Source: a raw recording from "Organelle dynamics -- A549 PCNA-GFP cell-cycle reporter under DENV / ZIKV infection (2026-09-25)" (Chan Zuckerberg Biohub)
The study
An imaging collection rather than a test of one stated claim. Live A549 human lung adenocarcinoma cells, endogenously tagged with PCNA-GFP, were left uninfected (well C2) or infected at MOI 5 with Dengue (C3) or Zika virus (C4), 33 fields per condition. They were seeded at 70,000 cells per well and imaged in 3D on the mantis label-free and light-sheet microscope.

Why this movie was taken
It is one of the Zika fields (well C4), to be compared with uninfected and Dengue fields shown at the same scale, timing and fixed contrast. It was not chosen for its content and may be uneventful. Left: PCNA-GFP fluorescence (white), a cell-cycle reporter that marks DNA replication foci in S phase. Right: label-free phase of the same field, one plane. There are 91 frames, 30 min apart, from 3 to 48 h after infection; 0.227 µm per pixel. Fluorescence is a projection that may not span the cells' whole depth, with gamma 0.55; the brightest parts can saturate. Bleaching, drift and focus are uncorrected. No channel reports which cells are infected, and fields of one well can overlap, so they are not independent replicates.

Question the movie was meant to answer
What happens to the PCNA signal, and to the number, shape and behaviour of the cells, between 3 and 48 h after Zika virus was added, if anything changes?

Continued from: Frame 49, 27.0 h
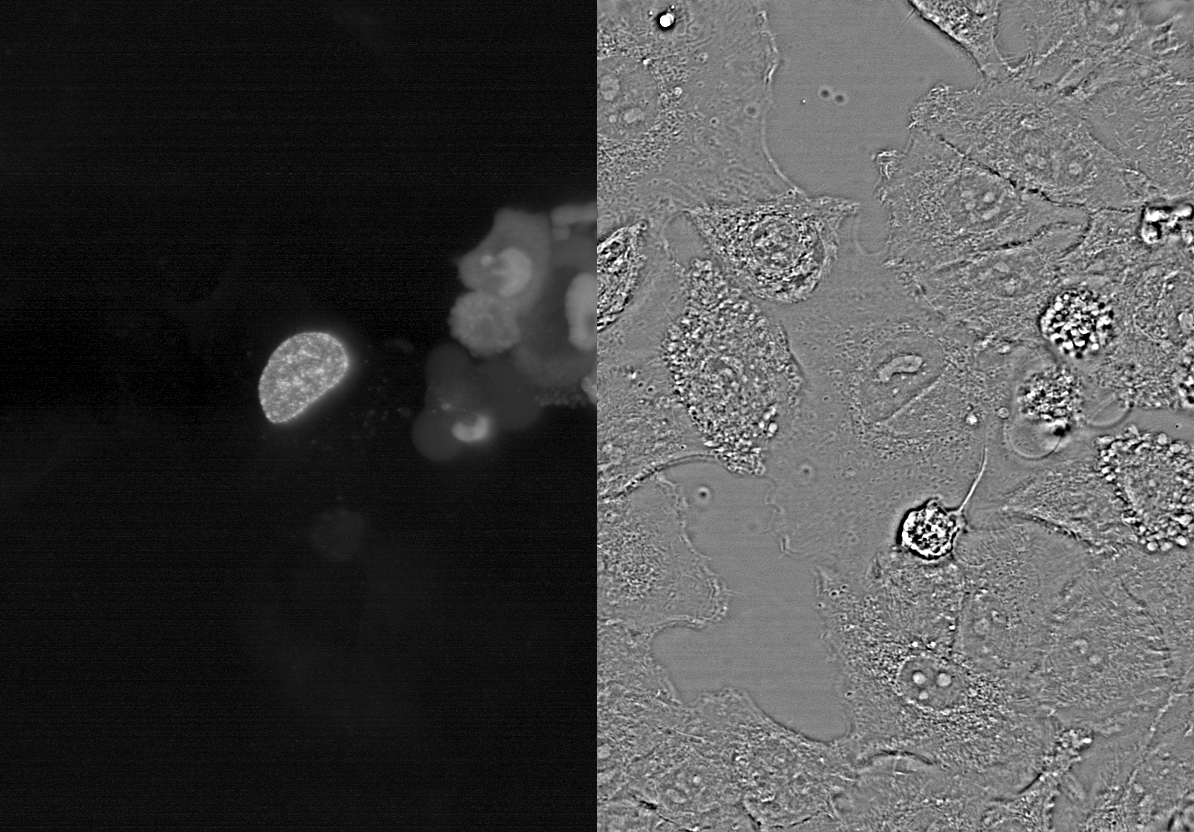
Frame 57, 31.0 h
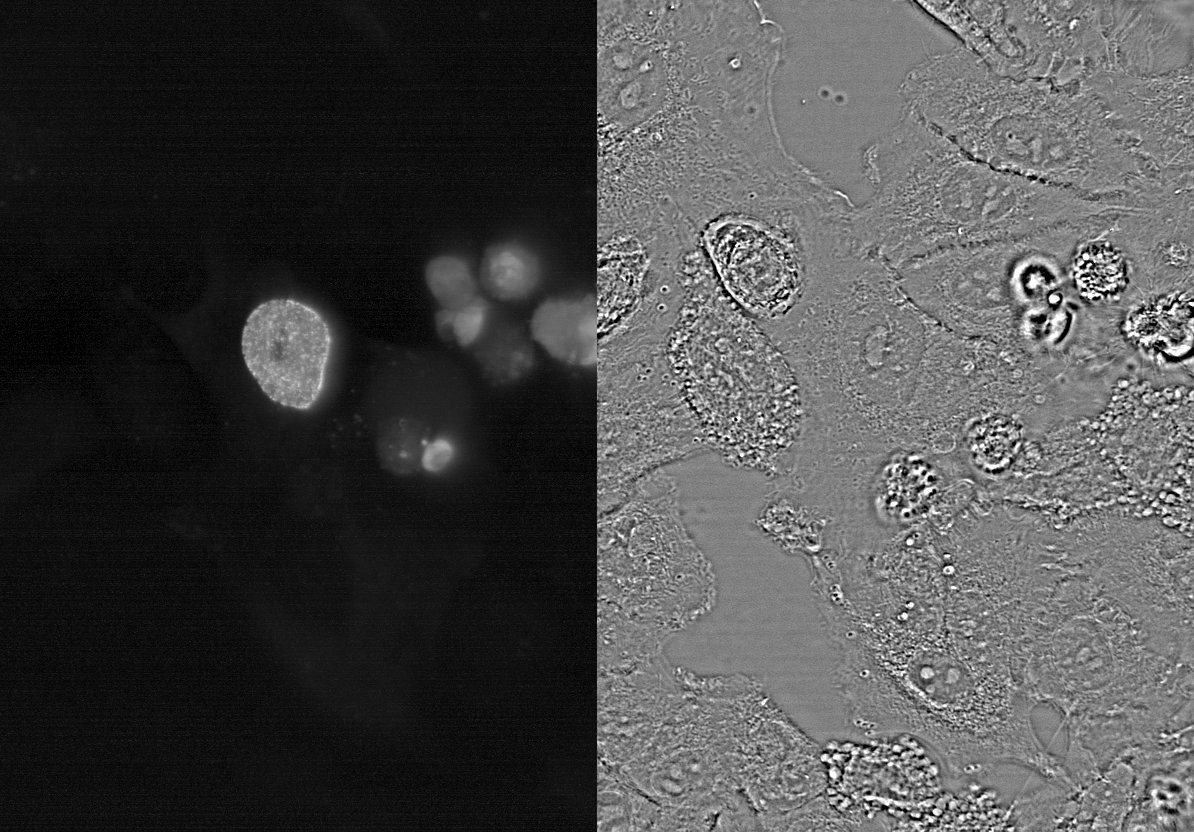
Cell death has now reached the two labelled cells still spread at the field edge, including the probable sister whose nucleus had filled with PCNA. Their cytoplasm remained broad until 30.5 h, although the sister's nucleus had already shrunk; by 31.0 h both cells are compact, beaded bodies with diffuse PCNA. The speed, blebbing and clustering favour apoptosis over mitosis, though respreading would refute that. Normal-looking import therefore did not predict survival. The earlier corpse beside them broke into smooth, PCNA-filled spheres by 28.5 h. In other cells one flavivirus replication cycle takes about 24 h [PMC7354628], so 31 h is late enough for abundant virus and virus-induced death is plausible, but unproven.

The elongated cell is still replicating 13.5 h into S phase, longer than the neighbour's 11.5 h. Its nucleus has rounded and more than doubled in area since S entry, from about 180 to 400 µm², whereas the neighbour's grew only from about 200 to 260 µm². Puncta remain fine and the rim sharp, so growth continues while replication is probably slow or stalled, for unknown reasons.

At the lower edge a cell rounded by 29.5 h, then flattened into a beaded mass, which fits division. The upper-left granular cell has retracted its protrusion and compacted; its fate is unclear.

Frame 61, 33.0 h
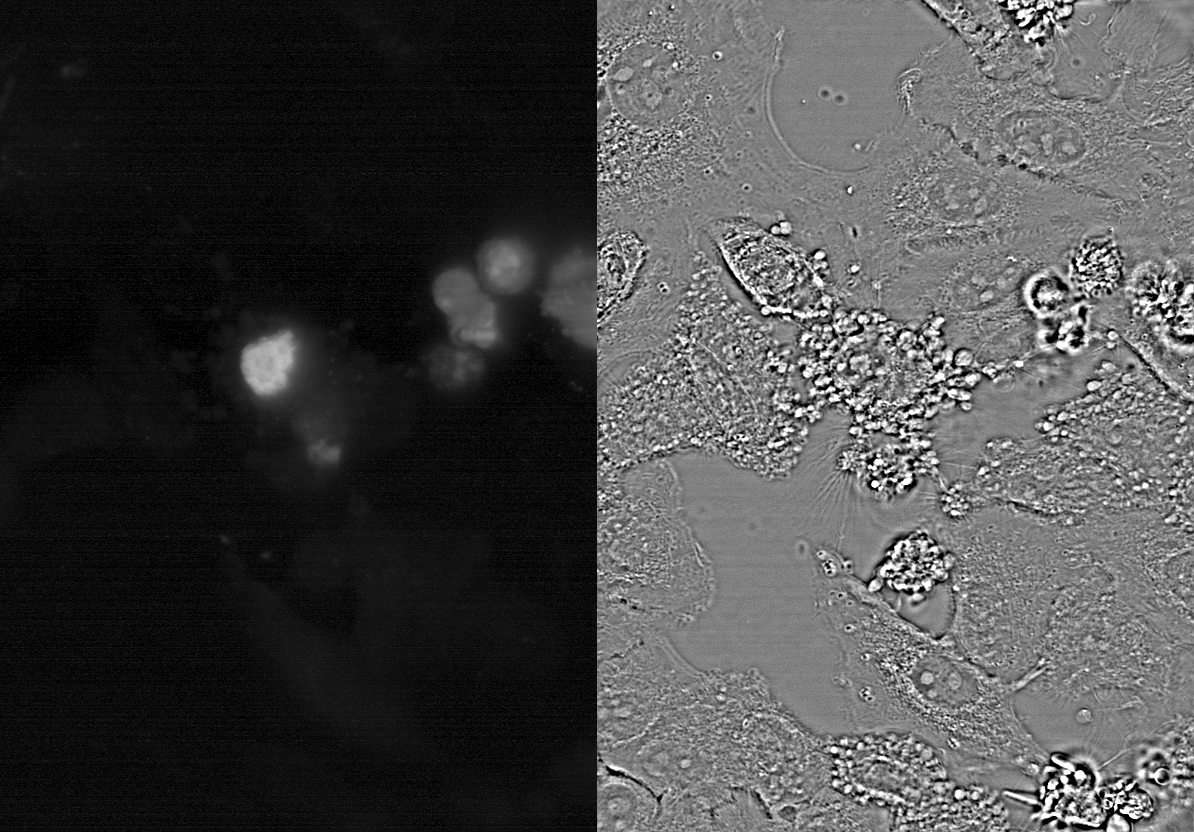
The elongated cell has died, and its loss of replication foci was probably part of the failure and not a normal end to S phase. Its nucleus still held fine puncta at 32.0 h, 14.5 h after S entry; by 32.5 h most had faded into smooth PCNA with a thin rim, without the large late clusters its neighbour showed. By 33.0 h the nucleus has shrunk to a bright, irregular mass and the cytoplasm into blebs, while PCNA stays nuclear, so apoptosis fits better than mitosis. The first daughter also died soon after its foci faded, hinting at replication stress, though a very rapid S-phase finish remains possible.

Unlabelled cells have also collapsed into beaded masses at the top, lower-right and central gap, probably further deaths, opening bare substrate. The edge pair has not respread, supporting its death. Yet a left-edge cell rounded at 31.5 h and was spreading by 32.0 h, consistent with division. Zika remains an unproven cause.

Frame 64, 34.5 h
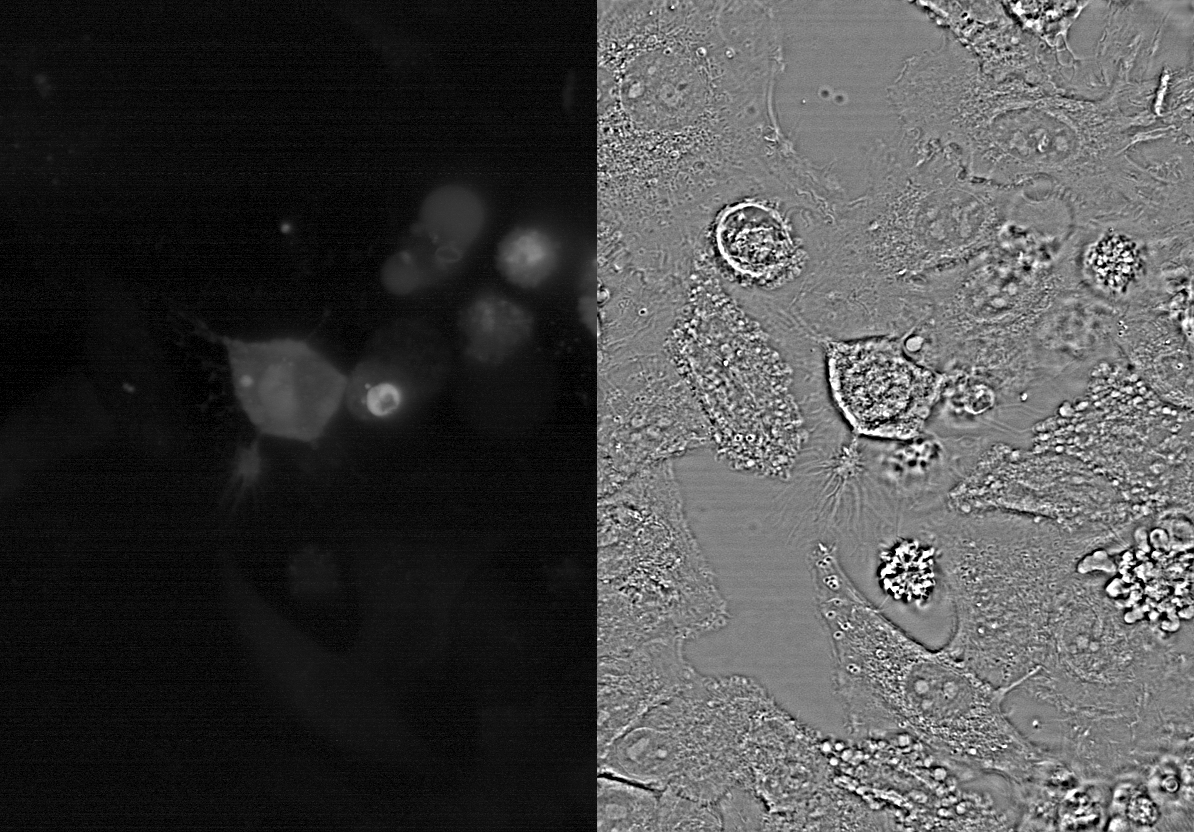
The elongated cell has now lost nuclear retention of PCNA as its collapse continues. Its blebbed body pulled inward by 33.5 h, while the nucleus, already shrunk to about a third of its 32.5 h area, developed dark holes and a small PCNA-positive fragment appeared beside it. At 34.0 h PCNA was still packed into a sharp half-moon, but by 34.5 h it fills a compact, angular cell held by retraction fibres, with only a faint nuclear imprint. Nuclear-envelope or pore failure probably released it. The plasma membrane still holds most of it, although total signal has dropped by about a third, so some may have leaked or left the imaged depth. Spread of PCNA on retraction fibres can also mark mitotic entry, but the earlier nuclear shrinkage, fragment and blebbing, with no metaphase plate, strongly favour death.

Older corpses persist as pale PCNA-filled balloons, and one keeps a bright PCNA ring, probably around condensed nuclear remains. The upper-left granular cell has rounded into a smooth-edged sphere, dying or dividing. A beaded mass appeared at the right edge at 34.5 h, either a new death or a drifted corpse. Several neighbours remain flat with intact nuclei, so damage is uneven.

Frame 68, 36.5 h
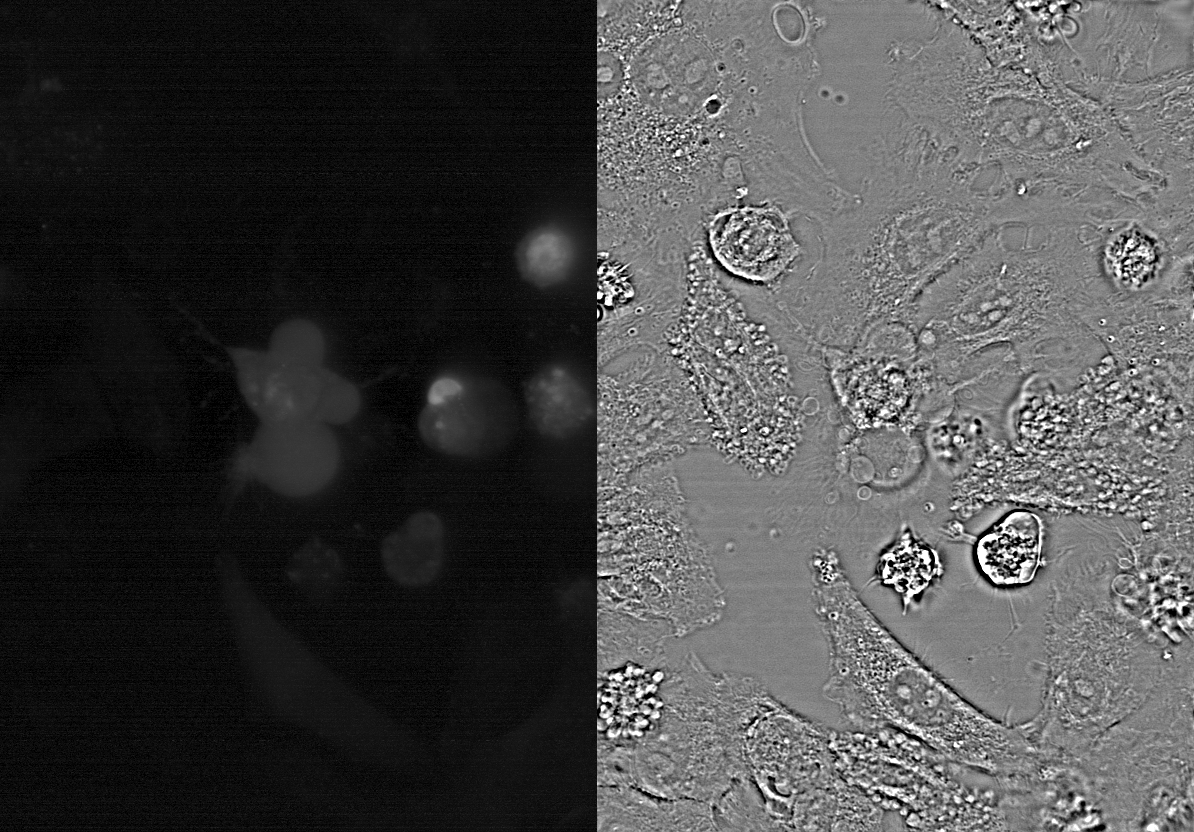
The elongated cell's death is now clear: it has passed from contraction into swelling. A smooth bulge emerged at 35.0 h, and by 35.5 h several balloons surrounded the shrunken body and have persisted. PCNA first filled the largest balloon more brightly than the body; within an hour, as the balloon widened from about 18 to 22 µm, its signal fell by a third to match the body's, which held steady. The PCNA there is therefore probably soluble and being diluted by water entry, with some leakage possible.

Below it, a flat cell contracted at 35.0 h into a beaded ball with faint diffuse PCNA. It has become smoother but neither divided nor respread, so death is likely. The upper-left granular cell has stayed round for 2 h, longer than the divisions seen here, favouring death or arrest. A beaded mass at the lower-left edge is a new death or a drifting corpse.

Older corpses are loose: one ballooned pair vanished at 36.0 h and the ringed one shifted, leaving flat cells with intact nuclei more visible where they had lain. No replicating PCNA nucleus remains in view, and Zika's role is still unproven.

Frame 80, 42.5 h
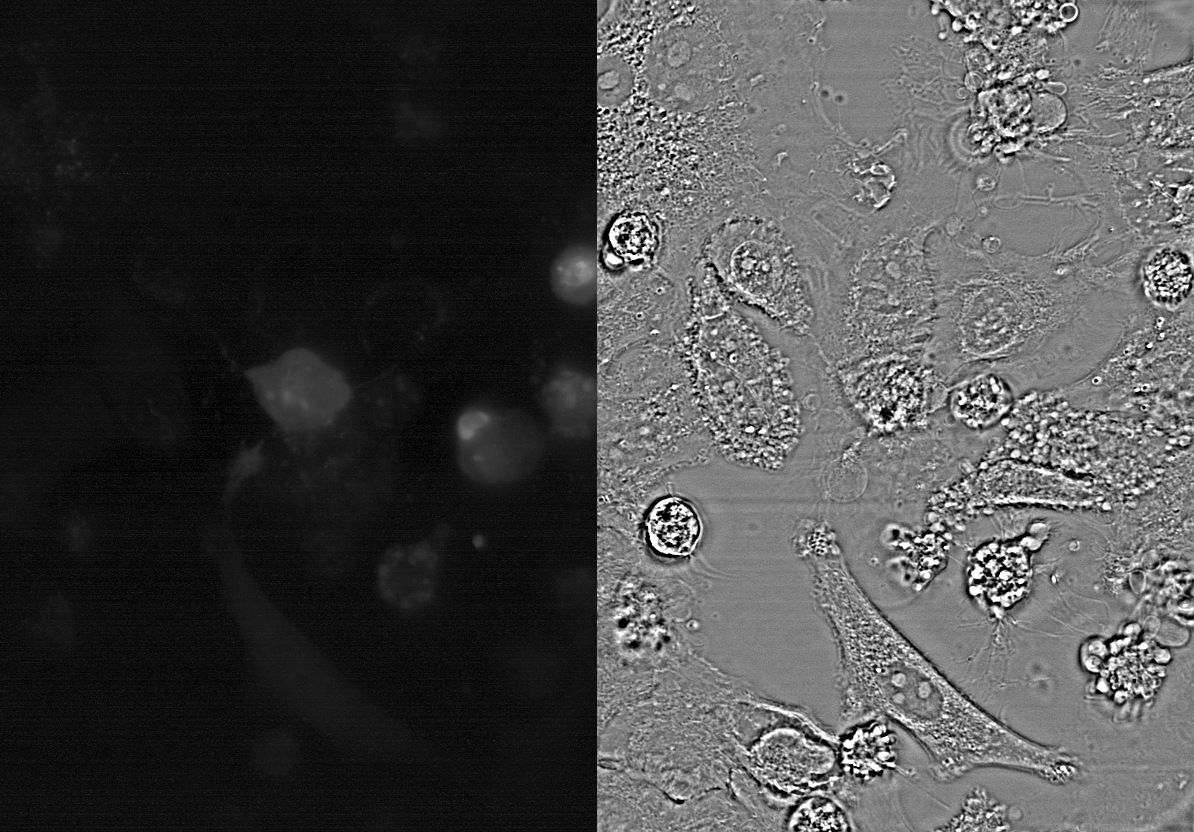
Cell death is now opening the sheet, while the elongated cell's corpse is losing its PCNA one compartment at a time. Its largest balloon keeps widening, to about 30 µm by 39.5 h, and its signal falls steadily to about a third of the 36.5 h level; it is barely visible at 40.5 h and gone by 42.5 h, yet the shrunken body keeps its signal. The balloon was therefore probably sealed off from the body. Dilution by water entry could explain much of the early fade, and its overstretched membrane probably leaked at the end.

New collapses follow the earlier sequence of retraction, then beading. A flat left-edge cell contracts by 37.0 h, is compact by 38.0 h and has not respread. An upper-right cell contracts by 39.5 h and later balloons, the beaded cell at the lower edge balls up by 42.0 h, and a lower-right cell follows by 42.5 h; all are probably dying.

The upper-left granular cell has instead spread again from 37.5 h and shows a nucleus at 42.5 h, correcting the suggestion that it was dying; no division was evident. A spindle-shaped survivor stays attached with clear nucleoli. No PCNA foci or mitoses appear, and Zika's role remains unproven.

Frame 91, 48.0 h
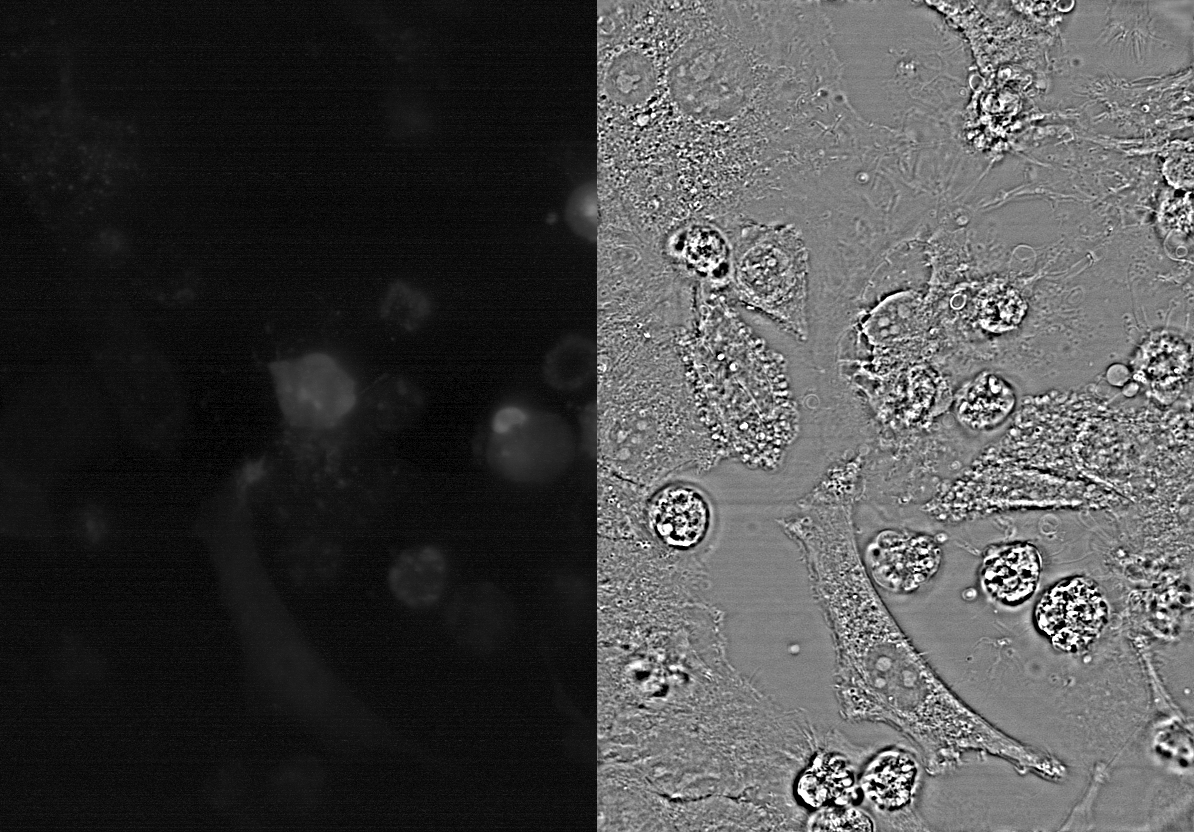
Cell death continues to the end of the movie, and recent corpses move from a blebbing phase into rounder forms. A flat cell near the elongated cell's corpse contracted by 43.5 h into a sphere on radiating retraction fibres, with faint diffuse PCNA. Though mitosis-like at first, it neither divided nor respread, so it is probably dead. Its neighbour's margin recoiled into a thick crescent, and a lower-left cell collapsed in the same hour. The lower-right beaded cell became a smoother sphere by 44.5 h, probably as its blebs were reabsorbed or swelled together.

At the right edge a cell still flat at 45.0 h snapped into a ball on retraction fibres by 45.5 h, and its faint PCNA forms a ring; it then blebs without respreading, so it is a new death. The elongated corpse and the ringed one still hold PCNA, so their remaining membranes leak little.

The spindle-shaped cell broadens one end, and the upper-left cell remains flat with visible nucleoli. Early cycling has thus given way to uneven loss, with no foci or mitoses now. Three uninfected fields imaged the same way keep replicating and dividing to about this time without such collapse, which favours an infection-linked cause over imaging or culture stress, though no marker shows which cells carry virus.

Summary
PCNA clamps load onto replicating DNA as foci in S phase and return to the nucleoplasm when copying ends, so the few labelled A549 cells report their own cycle. Early on, the exposed sheet proliferated. A late-S cell at 3.0 h entered mitosis by 5.5 h, and its daughters began S phase at 9.5 and 10.0 h. A neighbour replicated from 7.5 to 19.5 h, coarsening its foci toward the end, and divided by 21.5 h. Unlabelled cells also divided, and sheet margins advanced.

Death then overlapped with cycling. The first daughter broke into PCNA-filled fragments at 22.5 h, and further cells contracted and blebbed from about 24 h. The edge pair collapsed at 31.0 h and the elongated cell at 33.0 h. The last likely division was at 31.5–32.0 h. Corpses then ballooned, and some compartments lost PCNA while others held it to the end, suggesting apoptosis followed by secondary necrosis. By 48 h many beaded spheres lay among flat survivors, including a spindle-shaped cell.

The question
The movie answers the descriptive part fairly clearly. PCNA changed from smooth nuclei and replication foci (3.0, 11.5, 22.0 h) to mostly diffuse signal in corpses (48.0 h), and total PCNA fluorescence in the field fell by about four-fifths. Bleaching is unlikely to explain this: one corpse kept its brightness from 36 to 48 h, and total signal at least doubled in three uninfected fields. Divisions added cells and helped fill gaps early; deaths, first seen at 22.5 h and widespread after 31 h, then replaced spread cells with rounded bodies and opened the sheet. Exact numbers were not counted, and cells crossed the field edge.

The Zika part is supported but not settled. Three uninfected fields kept replicating, dividing and filling gaps to about 48 h with no comparable corpses, so phototoxicity or general culture stress is unlikely. A second Zika field and one Dengue field also accumulated blebbing corpses and lost more than half their PCNA signal. That fits flavivirus-linked death, but each condition is one well, fields of a well may overlap, and infection is unmarked. In other work, wild-type A549 cells given Zika at MOI 0.1 kept their confluency for six days while cells lacking RIG-I died [PMC7349056], so death within a day at MOI 5 would be fast.

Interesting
1. Two cells died within about an hour of losing replication foci (21.5–22.5 h and 32.5–33.0 h), and neither formed the large late clusters seen in the neighbour and in uninfected cells. The second nucleus grew from about 180 to 400 µm² over some 14 h of fine foci. Stalled replication or clamp unloading during death could explain this; in another cell line, low-dose hydroxyurea inhibits mid- and late-S foci [PMC3447815]. Confidence is low with two cells. Faster imaging with γH2AX and caspase reporters, alongside a viral marker, would show which comes first.

2. The daughters of the 21.5 h division accumulated nuclear PCNA slowly. One nucleus was clearly brighter than its cytoplasm by 24.5 h; the other still was not at 25.5 h, sat inside a round PCNA-poor zone about 16 µm wide, and its cell died by 26.0 h. The first collapsed at 31.0 h. Uninfected daughters can be slow at 2 h but were clearly enriched by 3.5 h. The zone may be crowded organelles or viral membranes, since Zika replication vesicles cluster beside the nucleus in A549 cells [PMC13288479]; Zika infection also reduces the nucleoporins TPR, Nup153 and Nup98 [PMC7354628]. The observation is moderately secure, the cause a guess. An import reporter with nucleoporin and double-stranded RNA staining would test it.

3. Granular cells compacted, then spread again (right edge by 22.0 h; upper left from 37.5 h). Granular, compact cells also occur in uninfected fields and later flatten, so this look is not a sign of infection or imminent death. Confidence is moderate for recovery, low for cause. Tracking them with viral-antigen staining and annexin V would help.

